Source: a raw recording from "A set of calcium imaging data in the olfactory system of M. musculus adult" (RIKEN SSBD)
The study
Two-photon calcium imaging at several stages of the adult mouse olfactory system, comparing activity during nasal airflow (natural breathing, artificial sniffing or continuous flow) and during odors at several dilutions.

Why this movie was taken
It is one recording of many, not chosen for what it shows. The file name suggests guaiacol, field of view 2, trial 1. The mouse is alive and tracheotomized, with artificial sniffing, one cycle per 0.6 s (inferred). Mitral/tufted cells of the olfactory bulb express GCaMP3; that these are dendrites in glomeruli is inferred, as are odor name and dilution (1:1000). Both panels show the same 414 x 24 µm strip, 0.66 µm per pixel. Top: gray fluorescence. Bottom: dF/F against the mean of 48-53 s, blurred: black no change, red to yellow to white increase, blue to cyan decrease. Frames are 0.109 s apart, each the mean of 3 scans, from 48.0 to 75.8 s of an 81 s recording. Exposure lasts 12 s; onset is not recorded, inferred at about 55 s from other trials in the series. No motion or bleaching correction; detector offset not subtracted; no sniff trace.

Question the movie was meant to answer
Does fluorescence in this strip change around the odor exposure, and if so where, when, in which direction, and with any sniff-linked rhythm?

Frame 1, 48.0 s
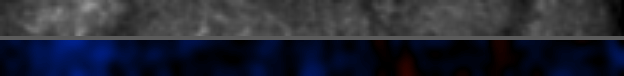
The strip probably crosses several glomeruli of the olfactory bulb, where sensory axons carrying one receptor type converge and release glutamate onto the apical dendrites of mitral and tufted cells. These output neurons make the GCaMP3, so the signal reports calcium entering their dendrites through glutamate receptors and voltage-gated channels. Local interneurons can hold that calcium down, directly or by reducing transmitter release from the axons. In other work, airflow alone can drive sensory neurons, so glomeruli may follow the sniff before any odor arrives. The experiment asks how guaiacol changes that activity: glomeruli with matching receptors should gain calcium, while others may be suppressed.

The odor is not yet expected, and the dendrites are at rest or under airflow drive only. Resting fluorescence fills the strip as mottled neuropil, strongest in one patch near one end, with darker gaps that could be glomerular borders or blood vessels. Calcium sits near its baseline mean almost everywhere. It is slightly lower in that brightest patch, and a few small spots elsewhere are slightly higher. The dip could be a trough between sniffs, slow spontaneous drift or slight tissue movement; one frame cannot separate these, and the 0.6 s cycle spans only five or six frames.

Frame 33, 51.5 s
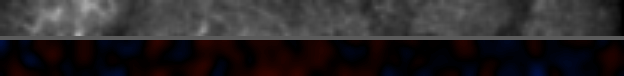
The dendrites at one end of the strip are already following the sniff, well before odor is expected. In the brightest patch and the long stretch of neuropil beside it, calcium signal rises and falls about once every 0.6 s from 48.0 to 51.5 s, by roughly 10% and 7% either side of the mean. The two move nearly together, with highs near 48.3, 49.0 and 49.5 s and lows between, so the deficit at 48.0 s was one trough of this cycle. Airflow through the nose probably drives their sensory axons once per cycle; in other work, a minority of tufted cells respond to inhaled clean air (PMC6597857).

The compartments beyond this stretch barely join in, swinging by 1-2%, so their axons probably gain little from air alone. The rhythm stops at a glomerular border while the tissue stays almost still sideways, so slow drift or whole-field movement explains it poorly. No sustained calcium response rides on the swings, as expected about 3.5 s before the inferred onset.

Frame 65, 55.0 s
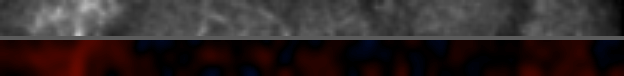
The dendrites keep following airflow, and no sustained response to guaiacol has emerged by the inferred onset. In the brightest patch, probably one glomerulus, calcium signal peaks about every 0.6 s, near 51.9, 52.5, 53.1, 53.8, 54.4 and 55.0 s, and the neighbouring stretch swings with it. The modest rise at 55.0 s falls on this schedule and is no larger than earlier ones, so it is another airflow pulse and not an odor response.

The patch dips a little deeper than usual at 54.7 s, but within one cycle it is back on schedule. Shared, periodic rises fit sensory axons driven together by each sniff. The farther compartments still show almost no rhythm. That argues against movement of the whole tissue, although thin processes beside the patch, probably dendrites, look clearer at some moments. An odor response would need to exceed these swings or break their timing.

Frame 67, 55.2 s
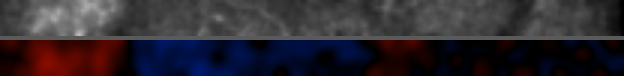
The brightest patch, probably one glomerulus, may be starting to gain calcium ahead of its airflow schedule, while the long stretch of neuropil beside it sits in the low part of its own cycle. The patch's small rise at 55.0 s was its regular airflow peak and had passed by 55.1 s. At 55.2 s, when the 0.6 s rhythm should bring the patch to a trough, its signal instead rises by about 11% and fills the patch up to its border. That mistimed rise would fit axons of one receptor type beginning to release glutamate onto their own mitral and tufted dendrites, and it is close to the inferred odor onset.

The neighbour's dip, about 5% at 55.2 s, is no deeper than its usual sniff trough, so neither inhibition nor a depth shift is needed to explain it. With the patch's departure seen in only one frame, an odor response remains tentative until it persists.

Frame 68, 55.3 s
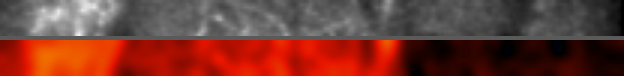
Guaiacol has probably reached the nose: calcium signal jumps within one frame (0.11 s) in the brightest patch and in the long neuropil stretch beside it, well beyond any earlier airflow swing. The likely cause is sensory axons releasing glutamate together, depolarizing mitral and tufted dendrites and letting calcium in. Both gain about 30% in this step: the neighbour goes from below baseline to clearly above it, and the patch, which started higher, stays highest. The rise ends abruptly at a border, beyond which the neuropil gains little. The responding stretch spans about 250 µm, more than one typical mouse glomerulus, so several are probably recruited while others receive little matching input.

This weakens the earlier reading of a response confined to the brightest patch; that patch may simply have led by one frame. Thin processes in the neighbour also look clearer, as calcium entry or a depth shift could make them, so persistence remains the test.

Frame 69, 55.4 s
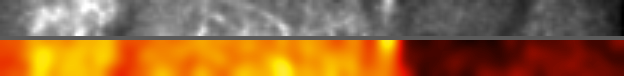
Mitral and tufted dendrites are still gaining calcium, which strengthens the case for an odor response: the signal has grown for a second frame in the brightest patch and along the neighbouring stretch, far beyond the baseline swings. Glutamate release from sensory axons is probably continuing within a single sniff, though GCaMP3's slow rise also spreads a brief calcium influx over several frames. The thin processes brighten without an obvious sideways shift, and both bright and dim neuropil gain signal, so a depth shift is now a weaker explanation.

The gap between patch and neighbour rises less, as expected if it separates two co-activated glomeruli with few labelled dendrites between them. The outer border stays sharp: just beyond it the neuropil barely changes, so its axons probably receive little guaiacol drive. The farthest compartment, past a dark gap, rises slightly; weak input, scattered light or fluctuation could each explain that. Suppression is not visible.

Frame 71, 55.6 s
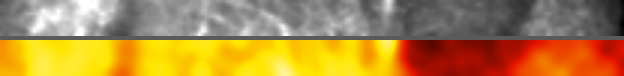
A second, later group of mitral and tufted dendrites is now joining the response. The farthest compartment, past the dark gap, climbs steeply at 55.5 and 55.6 s and its resting neuropil visibly brightens, roughly 0.2 s behind the first responders. Its dendrites probably belong to a different glomerulus whose sensory axons have less sensitive receptors or fire later in the sniff; local inhibition could also delay it. Scattered light is now an unlikely explanation, because the compartment lying between gains much less despite being closer to the strong responders. That middle compartment does creep up, from weak input or out-of-focus fluorescence.

The early responders, the brightest patch and its neighbouring stretch, jump once more by 55.5 s and then nearly level off. About 0.3 s after the response began, half a sniff cycle, their axonal drive may be waning, with inhibition or GCaMP3's slow kinetics shaping the plateau. A dip and renewed rise would show that the odor response, like the airflow swings before it, is paced by the sniff.

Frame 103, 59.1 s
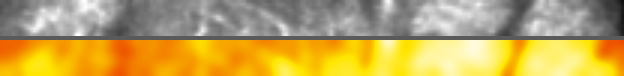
Guaiacol's response is paced by the sniff, and the two groups of glomeruli take opposite phases. The early patch and its neighbour dip at 55.7 s, crest near 100% above baseline at 56.1 s, then rise and fall every 0.6 s while each cycle's average declines. Each inhaled pulse of odor probably triggers a fresh burst of glutamate release from their axons, and receptor adaptation or interneurons reducing that release could shrink later cycles.

The middle compartment responds strongly but late, which corrects my earlier view that its axons receive little guaiacol drive. It climbs steeply through 56.2 s, reaches about 130% by 56.9 s and stays near that level; the farthest compartment leads it, then eases after about 57.6 s. These glomeruli probably need odor to build up over one or two sniffs, because their receptors are less sensitive or inhibition initially holds them back.

From about 56.9 s both late compartments dip as the early group peaks and recover as it falls. Later sniff timing, or inhibition recruited by the early group, could set this alternation. A brightness change across the field could not, and bleaching cannot explain signals that rise again each sniff.

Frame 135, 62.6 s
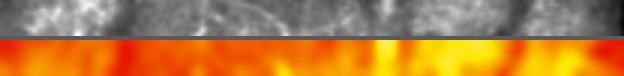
Odor-driven calcium is declining in every glomerulus on average, while each sniff still renews it and guaiacol presumably still flows. From 59.1 to 62.6 s the late compartments lose most, from about 120% to 85-90% above baseline in the middle one and from about 110% to 70-75% in the farthest; the early patch and its neighbour ease from about 50% to 40%. On top of that slow fall the early group swings by about 16% either side of its mean every 0.6 s, so sensory axons are probably still delivering glutamate sniff by sniff, less strongly.

The middle and farthest compartments keep the opposite phase, low when the early group is high, swinging by about 10%. The early group's pulses also come about 0.05 s earlier in the sniff than they did in plain air, as stronger odor drive could cause.

Receptor adaptation, inhibition of axonal release or falling odor concentration could produce the shared decline, with bleaching a possible small contributor. A narrow bright process beside the middle compartment, perhaps a dendrite, keeps its signal better than the neuropil around it.

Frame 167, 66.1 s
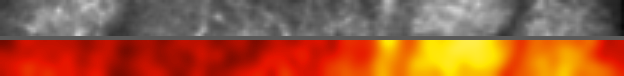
The glomeruli settle into a steady, sniff-paced response: middle-compartment mitral and tufted dendrites hold the highest calcium, while the early patch and its neighbour keep pulsing around a weaker level. The early group peaks near 50-55% and falls to 20-25% above baseline about every 0.6 s, and these peaks shrink little from 62.6 to 66.1 s, so its axons have not stopped responding; each sniff still drives them. Averaged over the cycle, the early group and the middle compartment decline only slightly, whereas the farthest compartment keeps fading, from about 70% to 50-55%. That uneven loss argues against bleaching or falling concentration alone and suits adaptation or inhibition acting differently on each glomerulus.

The middle compartment is not constant within a sniff. It and the farthest one dip as the early group peaks and rise as it falls. Its odor input may arrive later in the sniff, or interneurons excited by the early glomeruli may briefly hold it down. The bright texture and borders stay in place through these swings, and the sign changes at one border, so tissue movement is a poor explanation.

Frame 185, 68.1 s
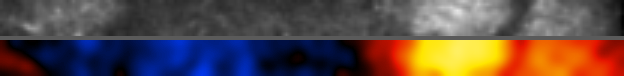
The early glomeruli lose their odor response within one sniff, just as middle-compartment dendrites gain calcium. The early patch and its neighbour pulse normally at 66.3 and 66.9 s, but the next pulse, due near 67.5 s, never comes: their signal runs down to baseline by 67.5 s and 10-15% below it by 68.0 s. This is about 12 s after the response began, so sensory axons probably lost guaiacol drive at odor offset. Falling below rest suggests that the drive airflow gave them beforehand is also reduced, through receptor adaptation or lingering inhibition.

The middle compartment, which had dipped with every early pulse, instead climbs from about 65% at 66.9 s to 113% at 67.6 s before easing to 86% by 68.1 s. The farthest compartment rises from about 36% to 65% and then eases. Their gain as the early group falls silent would fit release from inhibition, though a rebound of their own or odor clearing late could also do it.

The narrow process beside the middle compartment fades with the early group, so its dendrite probably shares their input. Opposite changes on either side of a fixed border, with no sideways slip, fit odor offset better than movement, although small depth changes are not measured.

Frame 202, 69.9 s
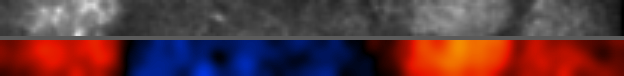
Airflow pulses return to the early patch as odor drive fades from the late glomeruli. The patch pulses about every 0.6 s, near 68.1, 68.7, 69.3 and 69.9 s. Its peaks climb from below baseline to about 26% above it, and the lows between them become shallower. This is the interval of the sniff rhythm that preceded odor, so its axons are probably regaining their response to airflow as adaptation or inhibition wears off. The neighbour stays 10-17% below baseline with only small pulses in step, as if its airflow drive is held down longer.

Middle-compartment dendrites keep calcium near 80% until about 69.2 s, then fall to 44% by 69.9 s, outlasting the early group by about 2 s. Slow odor clearance, persistent firing or slow calcium removal could sustain them. The farthest compartment declines too and swings oppositely to the patch, dipping at 68.7, 69.3 and 69.9 s.

The streak at the patch's outer edge disappears as the patch's bright spots return. This may be a process losing its own odor response, although a little depth movement could add to it.

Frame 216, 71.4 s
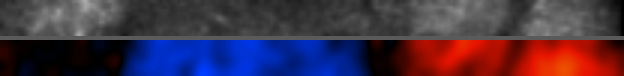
The early patch again rises and falls once per sniff, while odor-driven calcium drains from the middle glomerulus. The patch peaks at 69.9, 70.5 and 71.1 s, each time 25-30% above baseline, and returns to baseline at 70.3, 70.9 and 71.4 s. Its pulses have nearly stopped growing, so recovery of its airflow response has probably reached a plateau, with swings larger than in plain air before odor. The neighbour pulses in step but stays 10-19% below baseline.

The farthest compartment peaks at 70.3, 70.9 and 71.4 s, when the patch is low. Airflow or remaining odor could reach its axons at a later phase, or interneurons driven by the early glomerulus could set the timing. Middle-compartment dendrites rise briefly at 70.1 s, then decline from about 50% to 22% as input probably ends.

Each pulse scales the patch's whole texture up and down in place and stops at its border, as changing calcium in its dendrites would. Tissue tilt is therefore a weaker explanation, although small depth motion cannot be excluded.

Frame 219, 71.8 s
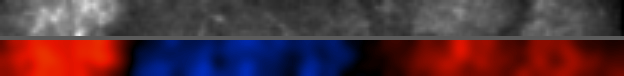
The early patch goes through another upswing, about 0.6 s after its previous high near 71.1 s, so the once-per-sniff rhythm holds for one more cycle. Its signal climbs from baseline at 71.4 s, slightly at 71.5 s and steeply by 71.7 s, then nearly levels off by 71.8 s. This rise over several successive frames makes single-frame noise unlikely and would suit airflow-driven sensory axons depolarizing mitral and tufted dendrites. The neighbour moves the same way but only becomes less negative, perhaps because weaker input or lingering inhibition still holds it below rest.

The farthest compartment falls as the patch rises, and the middle one follows by 71.8 s. Their fading odor response may explain part of this, but the mirrored timing also fits opposite sniff phases or inhibition between glomeruli. Bright spots in the patch gain signal where they are, together with the neuropil between them, which fits rising calcium better than tissue tilt; a faint thin process appearing in the neighbour at 71.8 s leaves room for slight depth motion.

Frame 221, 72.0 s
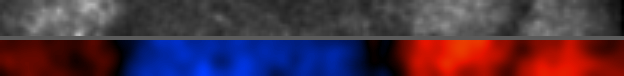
The early patch drops out of its upswing while the late glomeruli rise, completing another cycle about one sniff long. The patch's signal falls in two steps, from about 30% above baseline to 18% at 71.9 s and 8% at 72.0 s, close to 0.6 s after its previous low. The neighbour sinks slightly further below rest, whereas the middle and farthest compartments climb together over the same two frames. Airflow-driven sensory axons firing at opposite sniff phases, with inhibition between glomeruli, could produce this alternation.

The middle compartment's renewed gain shows that its calcium is not simply draining: a weak swing in step with the farthest compartment rides on its fading odor response. The patch's bright spots dim in place, along with the neuropil between them, as expected when calcium falls throughout one glomerulus. Slight depth motion may blur the thin process in the neighbour, but it would not by itself confine the fall and the rise to opposite sides of a glomerular border.

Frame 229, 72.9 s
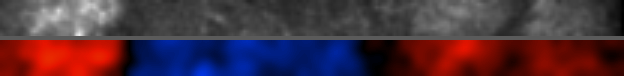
The early patch runs through one more full sniff cycle and starts another, keeping the 0.6 s rhythm. Its signal bottoms at 72.1 s, jumps to 34% above baseline at 72.3 s, falls back close to baseline by 72.7 s and is high again at 72.9 s. The neighbour follows in step but stays below rest at every phase, and its swings are about half as large as before odor. Reduced airflow drive, through adapted axons or lingering inhibition, would explain both; uniform bleaching would not spare the other glomeruli.

The farthest compartment mirrors the patch, dipping at 72.3 and 72.9 s and recovering between, while the middle one does so only faintly. Airflow-driven axons firing at opposite phases, or inhibition from the early glomerulus, could do this; borders and texture stay fixed, so tissue tilt is less likely. Both late compartments are weaker at 72.9 s than at 72.3 s, so residual odor-driven calcium is probably still clearing beneath the oscillation.

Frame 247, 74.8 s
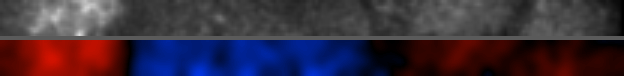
The early patch keeps pulsing once per sniff while the odor response in the late glomeruli drains away. The patch peaks near 72.9, 73.5, 74.1 and 74.7 s at a steady 26-31% above baseline and returns almost to baseline between, so little sustained odor-driven calcium remains in its dendrites. The swings are larger than in plain air before odor, so airflow may now drive this glomerulus more strongly.

The farthest compartment still alternates with the patch, peaking near 73.3, 73.9 and 74.5 s, while the middle one's rhythm is faint. Both sink to about 5-10% above baseline in their troughs by 74.8 s, consistent with residual calcium clearing after sensory input ends. The neighbour pulses with the patch yet stays 10-19% below baseline; lingering inhibition or reduced airflow input could hold it there, and a slow change of focus cannot be fully excluded.

Airflow drive at opposite phases remains the simplest account of the alternation. Thin processes in the neighbour look clearer at some phases, but the patch's texture brightens and dims in place.

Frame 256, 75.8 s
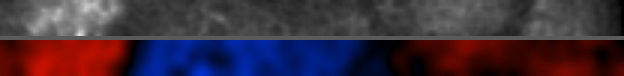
The early patch completes one more cycle and begins another, so its once-per-sniff rhythm lasts to the end of the movie. It falls to baseline by 75.0 s, climbs to about 27% above it at 75.3 s, falls again by 75.7 s and is rising at 75.8 s. Airflow still reaching its axons probably paces these pulses.

The late glomeruli stay 5-13% above baseline. The farthest mirrors the patch weakly and the middle one hardly at all. Their decline has nearly stopped, perhaps because a little residual calcium or airflow drive remains.

The neighbour remains 10-20% below baseline about 8 s after its collapse, dipping furthest when the patch is low. Its retained but small pulses show that it still receives some airflow drive, so lasting partial suppression or adaptation fits, though the cause is unproven. Guaiacol's staggered recruitment remains the strongest response; the late rhythm most simply reflects airflow acting again on the glomeruli that followed it before odor.

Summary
In the olfactory bulb, sensory axons carrying one receptor type converge on a glomerulus and excite mitral and tufted dendrites, whose calcium GCaMP3 reports; local interneurons can restrain this drive. Before odor, from 48.0 to 55.1 s, the brightest patch and its neighbouring stretch, together about 250 µm and probably several glomeruli, already rose and fell every 0.6 s by 7-10% either side of the mean, while the middle and farthest compartments hardly did. At 55.2-55.4 s calcium jumped in this early group. The farthest compartment followed at 55.5-55.6 s and the middle one by 56.2 s. The early group crested near +100% at 56.1 s and declined while pulsing once per sniff; the middle compartment reached about +130% by 56.9 s and declined slowly. During odor the two late compartments swung in opposite phase to the early group. Between 67.0 and 68.0 s, near the inferred odor offset, the early group collapsed below baseline as the middle compartment rose briefly to +113%; the middle fell to 44% by 69.9 s. The patch then recovered its sniff pulses over about 2 s, while the neighbour stayed below baseline with smaller pulses.

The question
Yes. Fluorescence rises around the inferred exposure: first in the patch and neighbour (55.2-55.4 s), then in the farthest (55.5-55.6 s) and middle compartments (by 56.2 s), and it subsides from about 67 s. Decreases follow odor: the patch dips briefly below baseline (67.5-69.2 s) and the neighbour stays about 14% below to the end. A rhythm of 0.60 s is present throughout: only in the early group before odor, in all compartments during odor with the middle and farthest in opposite phase, and afterwards strongest in the patch. The early group's pulses come about 0.05 s earlier in the sniff during odor than before or after. Three repeats of the same odor show the same recruitment order, phase reversal and changes at offset. Sideways shift at the sniff period is only about 0.01 µm, the patch's texture scales in place and the sign reverses at one glomerular border, so the rhythm is probably mostly neural. There is no sniff trace, so its absolute phase is unknown, and small depth motion is not excluded.

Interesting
1. Airflow alone drives some glomeruli but not others, and odor adds a second set with opposite timing and an earlier phase in the first. Receptor-dependent airflow sensitivity, sniff-phase tuning or inhibition between glomeruli could explain this; sniff-locked excitation and suppression by clean air are known in other recordings (PMC6597857). I am confident of the rhythm and phase reversal, not of the cause. Imaging axonal glutamate release, varying or stopping the artificial sniff, and recording the sniff with a calcium-insensitive red marker would separate these and test residual motion.

2. At odor offset the middle compartment rises as the early group's next pulse fails. It had dipped with each early pulse, so release from inhibition is attractive, but a rebound of its own or late odor clearance is possible. I am confident of the sequence and unsure of the mechanism. Local GABA receptor block would test it.

3. After odor the patch's airflow pulses become larger than before (about 14% against 9% either side of the mean), while the neighbour sits below baseline and its pulses are about half their earlier size. Both directions recur in the repeats, although the neighbour's deficit is smaller there (4-7%). Receptor adaptation in the neighbour's axons or lingering inhibition could explain its loss. Confidence in reduced drive is moderate. Blank trials and longer recordings after odor would test how long it lasts.

